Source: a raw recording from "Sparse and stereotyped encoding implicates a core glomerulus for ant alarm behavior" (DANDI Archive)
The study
The authors image odour-evoked calcium responses in the antennal lobe, the brain's first smell centre, of living clonal raider ants (Ooceraea biroi). They ask how alarm pheromones are represented across its glomeruli and how alike this is between individuals.

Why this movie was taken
It is one of many recordings, from the unilateral alarm pheromone set; others use other alarm pheromones, general odorants or paraffin oil (negative control). It was not chosen for what it shows. A worker 97-104 days into adulthood expresses GCaMP6s in olfactory sensory neurons (ObirOrco-QF2, 15xQUAS-GCaMP6s; also ie1-DsRed); it brightens as calcium rises in their axons. Right antennal lobe; up lateral, right anterior, possibly rotated or mirrored. 48% 4-methyl-3-heptanone is given from 2.3 to 7.3 s. Left: fluorescence. Right: rise over the first two volumes (largest dF/F among planes; falls not shown). Both project 8 of 33 planes, 15 µm apart, 35-140 µm deep, so depths overlap. 40 volumes, 0.83 per second, 0-47.18 s; 0.385 µm per pixel. Sideways movement was corrected per plane; residual movement or depth drift can cause speckle, patches or bright edges on the right. No bleaching correction is stated.

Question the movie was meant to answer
Does calcium in the sensory axons change around the odour, and if so where, when and for how long?

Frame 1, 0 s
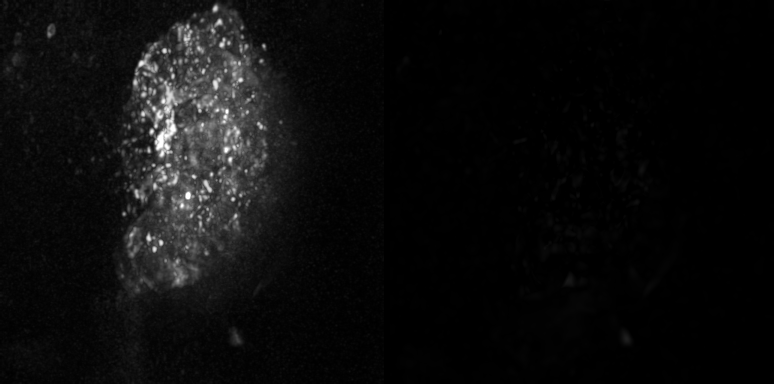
The right antennal lobe of this worker is at rest, 2.3 s before the odour. It is packed with the axon endings of olfactory sensory neurons, whose cell bodies lie out in the antenna. In other work on ants and flies, neurons sharing an odorant receptor converge on the same glomerulus, and clonal raider ants have about 500 glomeruli. An odorant opens receptor-Orco channels in the antenna, spikes travel down the axons, and calcium enters the terminals to drive transmitter release onto projection neurons and local interneurons. GCaMP6s here reports that presynaptic calcium, not the output of those downstream cells.

The 4-methyl-3-heptanone pulse will test whether this alarm pheromone recruits a few glomeruli or many, and whether calcium outlasts the odour. The axons already outline the lobe with resting fluorescence, a diffuse mesh of neuropil studded with bright puncta. The puncta may be varicosities, axon bundles or indicator deposits; brightness alone does not mean activity, because indicator amount also sets it. The dF/F map is almost empty, with only faint scattered flecks that do not fill glomerulus-sized areas. Since this volume is part of its own baseline, that near-silence is partly built in, and it cannot rule out steady spontaneous firing.

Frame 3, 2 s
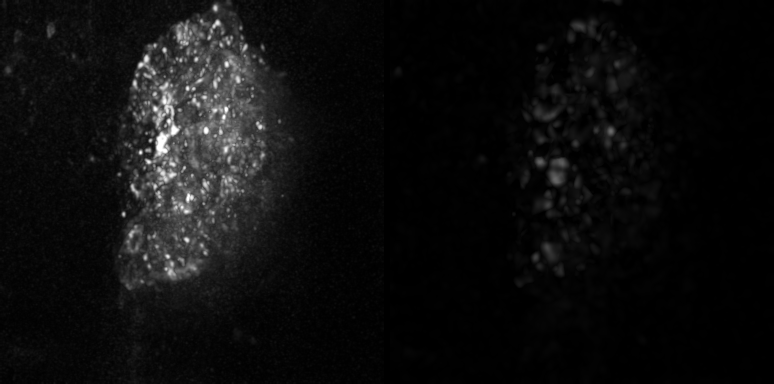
The antennal lobe shows no odour response yet, because sensory-axon calcium cannot be credited for the patches that now appear. This volume, at about 2.4 s, falls right at odour onset. Dim dF/F patches cover much of the lobe, the strongest in the nominally posterior half, and some are rounded and roughly 10 µm across, plausible for single glomeruli.

Yet the resting puncta have rearranged throughout the lobe, while its overall fluorescence has risen by only 2-3%. Calcium should brighten axons in place, so the brain probably shifted in depth, bringing different neuropil into each plane. The axon pattern changed as much between 0 and 1 s as between 1 and 2 s, and a body beyond the medial side had already vanished by 1 s, so the brain was moving before any odour arrived. The map looked silent at 0 and 1 s mainly because those two volumes are its own baseline. A real early response may be mixed in; patches that grow at fixed sites during the pulse, without matching tissue movement, would support it.

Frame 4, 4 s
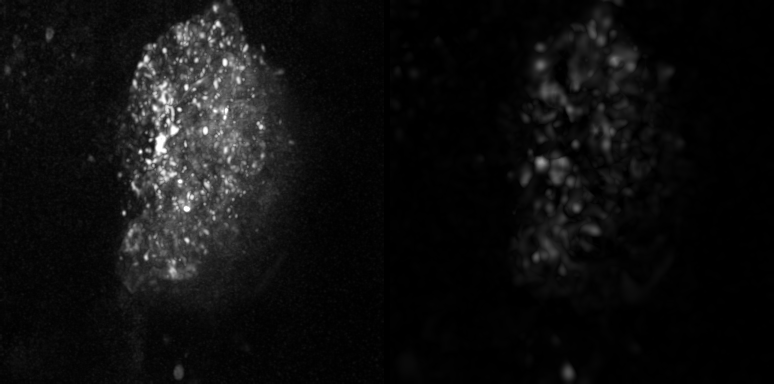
Roughly 1.3 s into the pulse by volume count, the antennal lobe still gives no clean picture of glomeruli loading with calcium. The dF/F patches have spread and brightened, mostly toward the lateral end, but many are crescents and streaks. The puncta keep rearranging, and the lobe's fluorescence has risen only slightly. An oval body well outside the lobe, on the medial side, has also come into view and registers as a rise. It lies beyond the sensory terminals, so brain movement continues, with depth drift creating much of this pattern.

The test of fixed sites is mixed. The two-part patch in the posterior half holds its place and strength, while its small posterior neighbour roughly doubles. Axons responding to 4-methyl-3-heptanone could do this, but tissue that goes on shifting could as well. Two faint compact spots have also appeared at the lobe's posterolateral edge. Sites that keep their rise when the tissue moves back would favour calcium, and sites that lose it would favour displacement.

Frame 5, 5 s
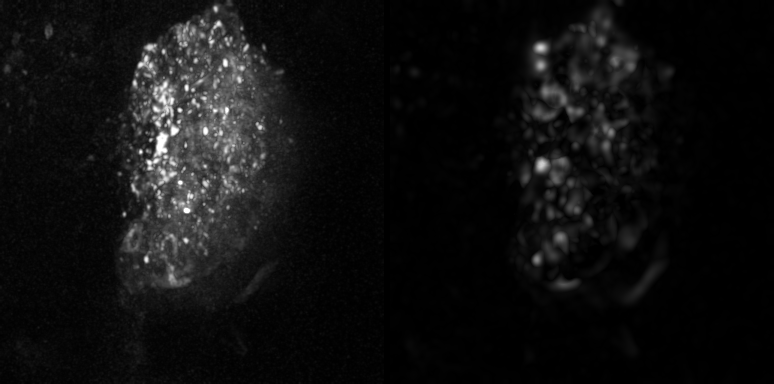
The first credible calcium response appears about 2.5 s into the pulse, in sensory axons at the lobe's posterolateral edge. A compact spot there about 5 µm wide jumps from roughly 45% to 160% dF/F in one volume, and its axons brighten in place in the raw fluorescence while the surrounding puncta have hardly changed their match to baseline. In a repeat trial of this odour in the same ant, the same place also lights up at this time. The delay is probably mostly the odour's travel to the antenna. At the medial end, a ring of axons starts to brighten where another response may be beginning.

Movement still produces most of the other patches. The small patch beside the two-part one has brightened again, but it stays dark through the pulse in the repeat trial, so displaced tissue explains it better. The medial neuropil shows curved outlines, a bright rim registers as a rise, an elongated structure beyond the lobe has come into view and the oval body has vanished, all within one volume.

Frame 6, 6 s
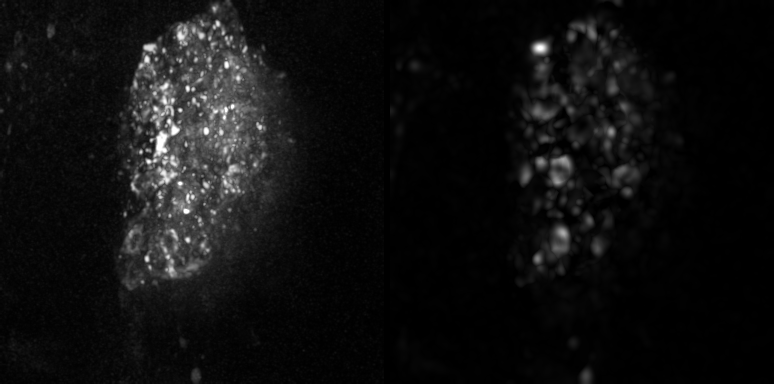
About 3.7 s into the pulse, sensory axons in an anterior glomerulus begin to load with calcium, and those at the medial end continue to. The anterior site triples within one volume, from about 18% to 53% dF/F, and the medial one reaches about 85% over a ring of axon endings that is brightening in the raw fluorescence. The posterolateral spot has climbed again to over 200%. Staggered onsets could reflect receptors of different sensitivity as the odour concentration builds, though volumes 1.2 s apart time them only coarsely. Few recruited glomeruli would fit other work in this species, in which 4-methyl-3-heptanone activates only a handful (PMC11265976).

Movement still shapes the rest. The small patch beside the two-part one has dropped sharply while that neighbour brightened, and the fainter of the paired posterolateral spots has halved. Such opposite changes fit depth drift. The medial border has pulled in, the elongated structure beyond it has gone, and two small bodies have appeared further medially.

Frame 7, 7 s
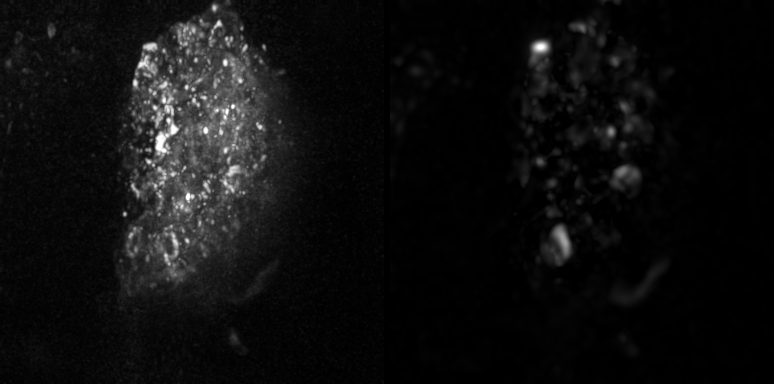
The antennal lobe now shows a credible odour response, because the widespread dF/F patches fade just as the pulse ends while three sites keep rising or hold. The tissue has moved back toward its baseline depth: the axon pattern resembles the first volume more closely than at 5 or 6 s, and rises elsewhere in the lobe fall by half. Displaced neuropil should lose its false rise, while calcium-loaded terminals should stay bright. The anterior site has filled into a compact, rounded area about 12 µm across, the medial one has become an oval with a bright edge over a ring of axon fluorescence, and the posterolateral spot is undiminished. A few glomeruli therefore probably respond to 4-methyl-3-heptanone, and the same three places respond in a repeat trial of this ant.

The two-part patch, by contrast, has almost disappeared. So complete a loss in one volume, with odour present until about now, is fast for GCaMP6s and fits movement better.

Settling is incomplete: an elongated structure has reappeared beyond the medial end, and the medial site's edge-weighted brightness could partly reflect displacement. Decay of these sites in place over the next seconds would strengthen the case for calcium.

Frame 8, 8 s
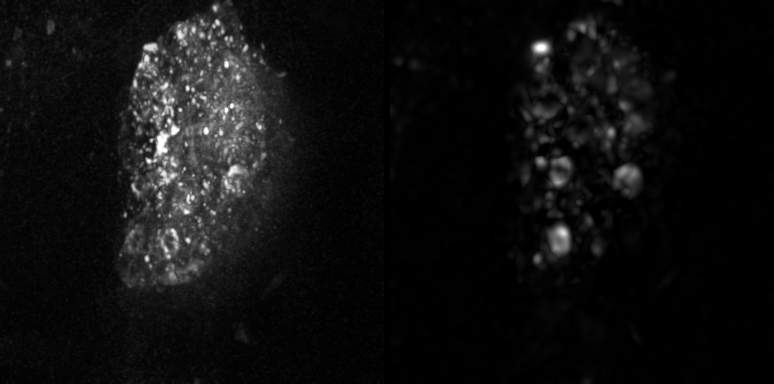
Calcium is probably still rising in a few glomeruli about 1.2 s after the nominal end of the pulse. The anterior site holds its place and climbs from about 60% to 85% dF/F. The medial one climbs by a similar amount and has filled in from an edge-weighted oval to a nearly complete patch over its axon ring, as expected if loaded terminals occupy the whole glomerulus. Slow indicator decay could hold a signal up but not raise it, so the axons are probably still being driven by odour lingering at the antenna or arriving late.

The two-part patch has returned beside its small posterior neighbour, as a ring roughly 10 by 13 µm. It left when the tissue neared its baseline depth and is back as that match worsens, so displacement explains it best. Sites that switch with the tissue are thus separating from the anterior, medial and posterolateral ones, which do not.

Movement has not stopped: puncta still rearrange, irregular dF/F patches have grown again in the posterior half, and the elongated medial structure has nearly vanished.

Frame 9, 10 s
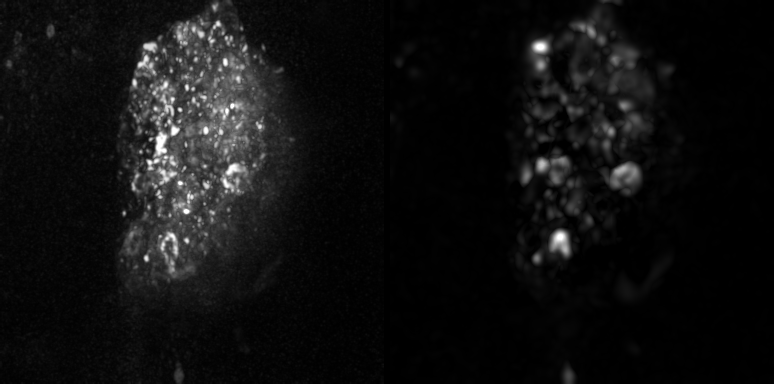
Calcium is still climbing in the sensory axons of the anterior and medial glomeruli about 2.4 s after the pulse. The anterior rise stays in place and reaches about 105% dF/F, over a cluster of axon endings that now forms a clearer ring in the raw fluorescence. The axons there were dim before the odour, so the ring probably emerges because calcium brightens its terminals, although a small depth shift may sharpen it. Growth this late suggests continued firing, or odour lingering at the antenna, rather than slow GCaMP6s decay alone.

The medial site has opened into a horseshoe, brightest laterally, while the axon ring beneath it has lengthened and changed outline. Its average rise has nevertheless increased to about 160%, so movement shapes the pattern without accounting for the response.

The posterior ring persists while its small neighbour brightens, as they do whenever the tissue is displaced. The elongated structure has returned, another body has appeared far medially, and the medial neuropil has dimmed, all signs of continuing depth drift.

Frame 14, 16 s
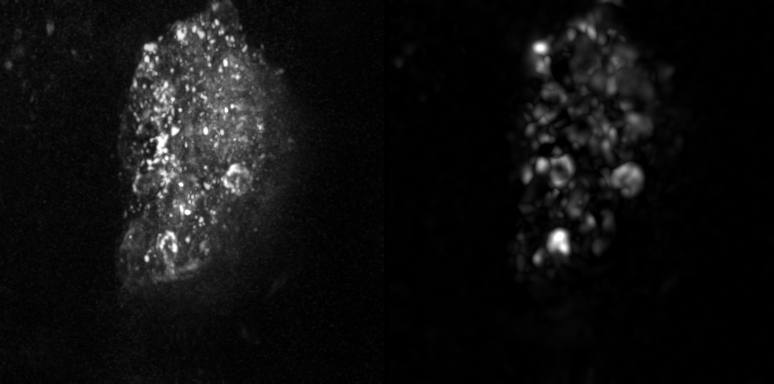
The sensory axons hold a plateau of calcium, with no recovery by about 8.4 s after the pulse. The anterior glomerulus stays near 105% dF/F over its ring of axon endings from 10 to 16 s, the medial site averages about 170-200%, and the posterolateral spot stays above 200%. In other neurons, GCaMP6s signal usually falls substantially within a few seconds once firing stops, so slow indicator decay alone is a poor explanation. The axons are probably still firing, perhaps because 4-methyl-3-heptanone lingers at the antenna. In flies, calcium in these axons can also outlast the odour (PMC5960692).

The posterior ring, its small neighbour and much of the weak, irregular dF/F pattern persist as well, but these vanished when the tissue moved back at 7 s, so they mostly mark a brain resting at a depth different from its baseline. Persistence alone does not identify a response; survival of that return does.

The medial site has switched between arch and fuller patch without a trend, and structures beyond the lobe come and go, probably through continuing small movements.

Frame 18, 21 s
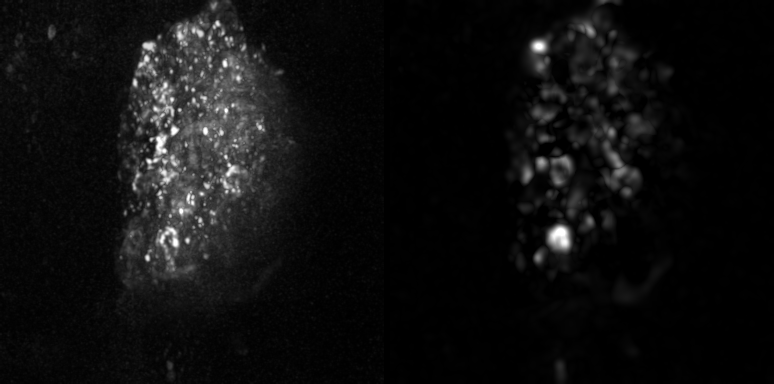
The anterior glomerulus is losing its rise for the first time, about 13.3 s after the pulse, while the medial one stays high. Falling calcium in its sensory axons is possible, but most of the dimming came in one early step, together with a narrow, elongated rise appearing along its edge. The ring of axon endings also broke into scattered puncta in the raw fluorescence. A depth shift probably caused that step. The slower fading since then could include recovery, with the axons firing less as odour clears.

The medial site kept its arch shape, then filled into a rounded patch in the latest volume, over an axon ring that changed little. That ring's stability makes sustained calcium there more plausible, though the sudden filling again suggests movement. The posterior ring dimmed early but persists, and some weak lateral patches have faded too. Since the sites do not fall together, any recovery is uneven among glomeruli or masked by drift, and structures beyond the lobe still come and go.

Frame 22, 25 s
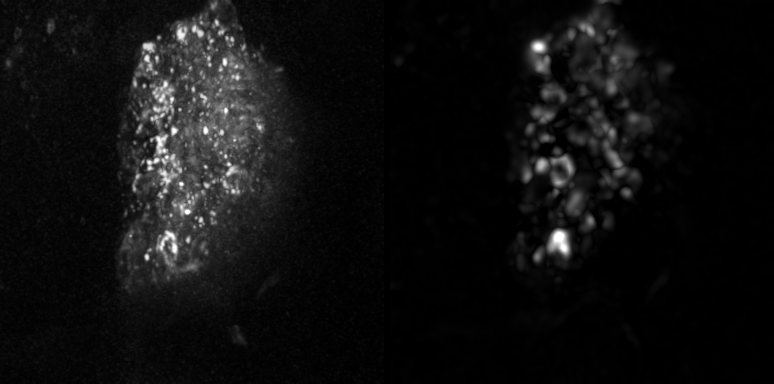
The anterior glomerulus is probably recovering about 18 s after the pulse, as calcium drains from its sensory axons. Its rise rebounded once, then dropped in the next volume and kept falling to a broken, faint outline at about 45% dF/F, less than half its plateau, with its axon ring thinning to an arc in the raw fluorescence. Falling calcium would dim the ring as well as the rise. The rest of the lobe's dF/F pattern and the elongated rise along this glomerulus's edge barely changed meanwhile, so a shift of the whole tissue does not explain the loss well, though it may explain the rebound.

The medial site kept its rounded patch for one more volume, then returned to an arch over a largely unchanged axon ring. Its filling at 21 s was therefore another passing shape change, while its brightness is undiminished, so recovery differs between glomeruli.

An oval of about 10 by 14 µm between the medial site and the posterior ring has brightened again after fading at 20-22 s. Such waxing and waning is probably drift, and it shows that glomerular size alone does not identify an odour response. The posterior ring and its small neighbour persist without decay.

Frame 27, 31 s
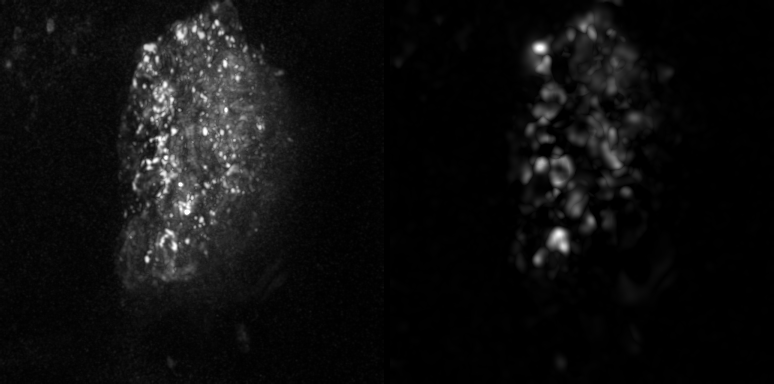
About 24 s after the pulse, sensory-axon calcium is probably falling in both the anterior and the medial glomerulus. The anterior rise shrank over several volumes from a broken outline to small fragments, below 30% dF/F, as its axon arc became less distinct in the raw fluorescence. The medial site, still bright, has lost about a third of its average rise, from nearly 200% to about 130%, and its axon ring has dimmed with it.

The posterior ring, its small neighbour and the oval between the ring and the medial site have changed little over the same interval. Those sites follow tissue displacement, so their steadiness argues that the brain has not simply moved back toward its baseline depth, and uncorrected bleaching would have dimmed them too. Less firing as the odour clears explains the selective decline better. The posterolateral spot has hardly fallen.

The medial site still switches between a fuller patch and an arch in successive volumes while bodies beyond the lobe come and go, so repeated brain movement, perhaps muscular or haemolymph-driven, continues to modulate its shape.

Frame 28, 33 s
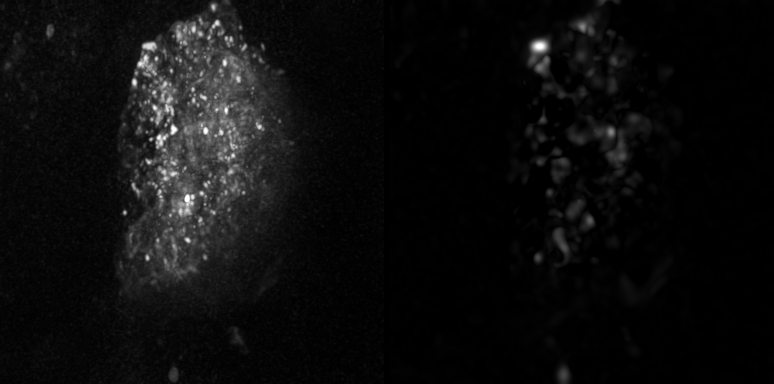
Most of the remaining rises collapse together about 25 s after the pulse because the brain shifts back toward its baseline depth. Within one volume the posterior ring dims strongly, its small neighbour nearly disappears and the rounded patches lateral to them break up, while bodies beyond the lobe change shape and position. Falling calcium alone would not rearrange them.

The shift also offers a test of recovery, because the tissue made a similar partial return at 7 s. Then the medial glomerulus stood at about 100% dF/F and the anterior one at about 60%; now they stand at about 40% and 15%. The medial site is a thin curved strip over an axon ring that is still faintly visible but much dimmer. The two positions do not match exactly, but calcium in both sets of axons has probably fallen well below its level at the end of the pulse.

The posterolateral spot stays above 200%, as it did in the earlier return, so it does not follow these tissue movements. Its terminals may still hold calcium, although a fixed change in tissue at the lobe's edge could prolong its rise. The late oval persists more dimly. Patches that return with the old axon pattern would confirm the displacement.

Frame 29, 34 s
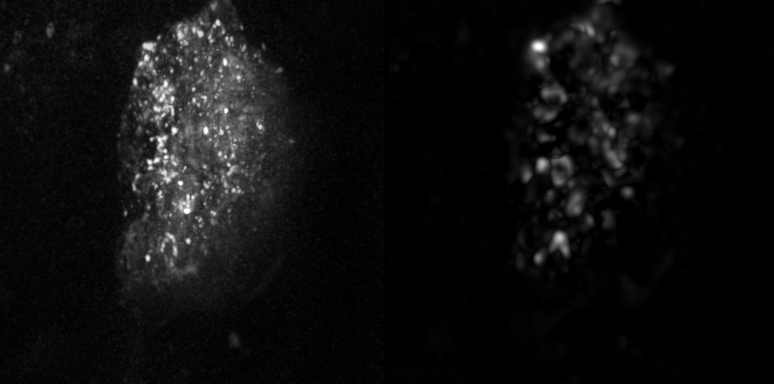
Many of the apparent calcium rises return together within about one volume, some 27 s after the odour ended, which shows that brain position creates them. The posterior ring and its small neighbour reappear in their old places, the late oval brightens, and paired curved patches re-form lateral to them. At the medial end the thin strip becomes an arch again, just as its ring of axon endings comes back in the raw fluorescence and the body far medially disappears.

A fresh burst of sensory-neuron firing could refill several glomeruli with calcium, but it would not restore missing axon outlines or remove a body beyond the lobe. The brain probably shifted toward its baseline depth at 33 s and then slipped back, perhaps through muscle contraction or haemolymph flow.

The anterior glomerulus behaves differently: its rise stays near 25% dF/F, about a quarter of its plateau, although the tissue is back where it was. That fits calcium that has largely drained away. The medial arch is also dimmer than before the excursion. The posterolateral spot hardly changed throughout, so movement of this kind does not produce it.

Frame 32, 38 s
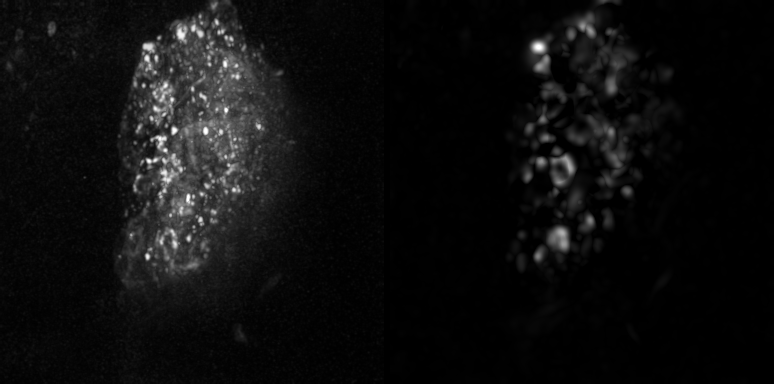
The sensory-axon sites diverge again about 30 s after the pulse, in a pattern that fits continuing brain movement better than calcium recovery. The late oval brightens for one volume, then fades until it is nearly lost, while the cluster of bright axon puncta over it thins in the raw fluorescence. The curved patches lateral to the posterior ring dim more gradually and break up. Over the same interval the posterior ring becomes slightly brighter and sharper, and a small patch beside the posterolateral spot strengthens.

The medial site holds its arch, then fills in during the latest volume as its axon ring loosens, further ring-like outlines appear in the medial neuropil and an elongated body shows beyond it. Unequal firing among glomeruli could raise some and lower others, but it would not redraw axon outlines. A small depth shift or tilt probably would, since each glomerulus meets the displayed planes differently. A posterior ring that strengthens so late is also weaker evidence for an odour response.

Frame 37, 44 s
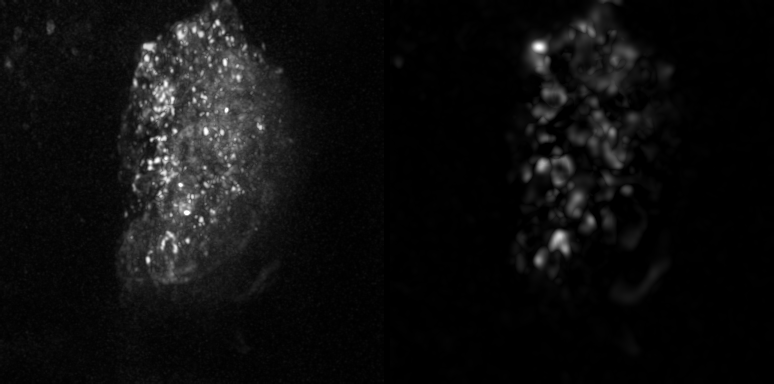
The antennal lobe regains much of its earlier dF/F pattern about 36 s after the pulse, most simply because neuropil is moving back into its displaced position. The late oval recovers over roughly two volumes and then holds, while the curved patches lateral to the posterior ring re-form into a ring. The ring's small posterior neighbour also brightens. Renewed sensory-neuron firing could raise calcium at these sites, but the axon puncta near the oval rearrange as it returns, and an axon arch sharpens at the medial site, whose filled patch opens again. Calcium alone would not redraw these outlines.

The loss at 38 s was therefore another reversible excursion. Most displaced sites then hold fairly steady for several seconds, though the posterior ring dims slightly at the end. The anterior glomerulus does not come back with them and stays near 20% dF/F, so its axons remain largely recovered. In the latest volume an elongated structure beyond the lobe's anteromedial border reappears with its own apparent rise, confirming that movement continues. At the medial site a remnant of the odour response cannot be separated from displacement; the posterolateral spot stays near 200% throughout.

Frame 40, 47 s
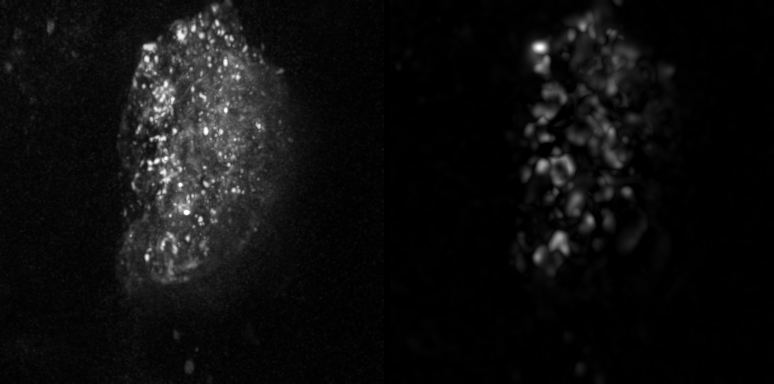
The sensory-axon sites show no lasting change over the final 3 s, and the recording ends about 40 s after the pulse with recovery uneven among glomeruli. The anterior glomerulus is down to about 17% dF/F, a sixth of its plateau. The medial site, at roughly half its peak, fills and reopens to an arch, and how much of that is calcium cannot be told. The posterolateral spot still stands near 200%. In a repeat trial of this ant it falls to about two fifths of its peak by this time, so either its axons recover slowly here or shifted tissue is prolonging the rise.

The posterior ring holds, while its small neighbour and the late oval dim for one volume and then return. These sites have followed tissue movement throughout and probably reflect neuropil resting away from its baseline depth. The elongated structure beyond the lobe fades as small bodies appear far medially, so slight brain movement continues.

Calcium thus rose in at least two and probably three glomeruli around the odour. Movement blurs the size of each response and hides when the medial and posterolateral ones end. Weaker responses elsewhere could be masked.

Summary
Olfactory sensory neurons carry odour signals from the antenna to the antennal lobe. In other insects, axons sharing a receptor converge on one glomerulus, where spikes let calcium into their terminals and trigger transmitter release. GCaMP6s reports that calcium, but dF/F also changes when neuropil shifts in depth.

The brain was already moving between 0 and 1 s, and from 2.4 s displaced neuropil spread false dF/F patches over the lobe. Amid these, a posterolateral spot jumped at 5 s, a medial ring of axon endings brightened from 5-6 s, and an anterior glomerulus rose from 6 s. At 7 s the tissue moved partly back to baseline: most patches faded, but these three sites did not. Anterior and medial rises climbed until about 10-12 s. The anterior one held to 16 s, fell below half by 25 s and was nearly gone by 33 s. The medial one declined from about 27 s. A second partial return at 33 s erased most displaced patches; they reappeared at 34 s and remained at 47 s.

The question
Yes, calcium probably rises in the sensory axons of a few glomeruli. The anterior and medial sites are best supported: they survive the 7 s tissue return, yet are far weaker in the similar return at 33 s, as expected if calcium rose and then fell. The posterolateral spot appears abruptly without matching tissue change and ignores both returns. All three also respond in a repeat trial of this ant and when it smells 4-methyl-3-hexanol. Few responding glomeruli fits other work in this species, in which 4-methyl-3-heptanone activates only a handful of about 500 (PMC11265976).

Responses begin about 2.5-3.7 s after nominal odour onset, probably mostly odour travel time. The anterior one stays above half its plateau until about 24 s and falls to a sixth by 47 s. The end of the medial response is blurred by movement, and the posterolateral spot has not recovered by 47 s. The posterior ring, its small neighbour and the late oval follow tissue movement and are not evidence of a response. Weak responses could be hidden.

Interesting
First, calcium keeps rising after the pulse and, in the anterior glomerulus, lasts over 15 s beyond it. Odour may linger at the antenna, or the axons may fire on; fly sensory axons can hold calcium beyond the odour (PMC5960692). I am fairly sure of the persistence but not of its cause. Measuring odour at the antenna while recording sensory neuron spikes would separate these.

Second, sensory axons outline rings at the anterior and medial sites that brighten with the response (16 s). Terminals may concentrate in a glomerulus's outer shell. I am moderately sure, since oblique sections or overlapping planes could also make rings. High-resolution stacks with a synaptic stain and labelled projection neurons would test it.

Third, bright puncta stud the lobe even at rest. In a worker this old they could be large varicosities, indicator aggregates or autofluorescent ageing pigment. I am sure they are present but unsure what they are. Comparing young and old workers, with and without GCaMP6s, using emission spectra and electron microscopy, would help.

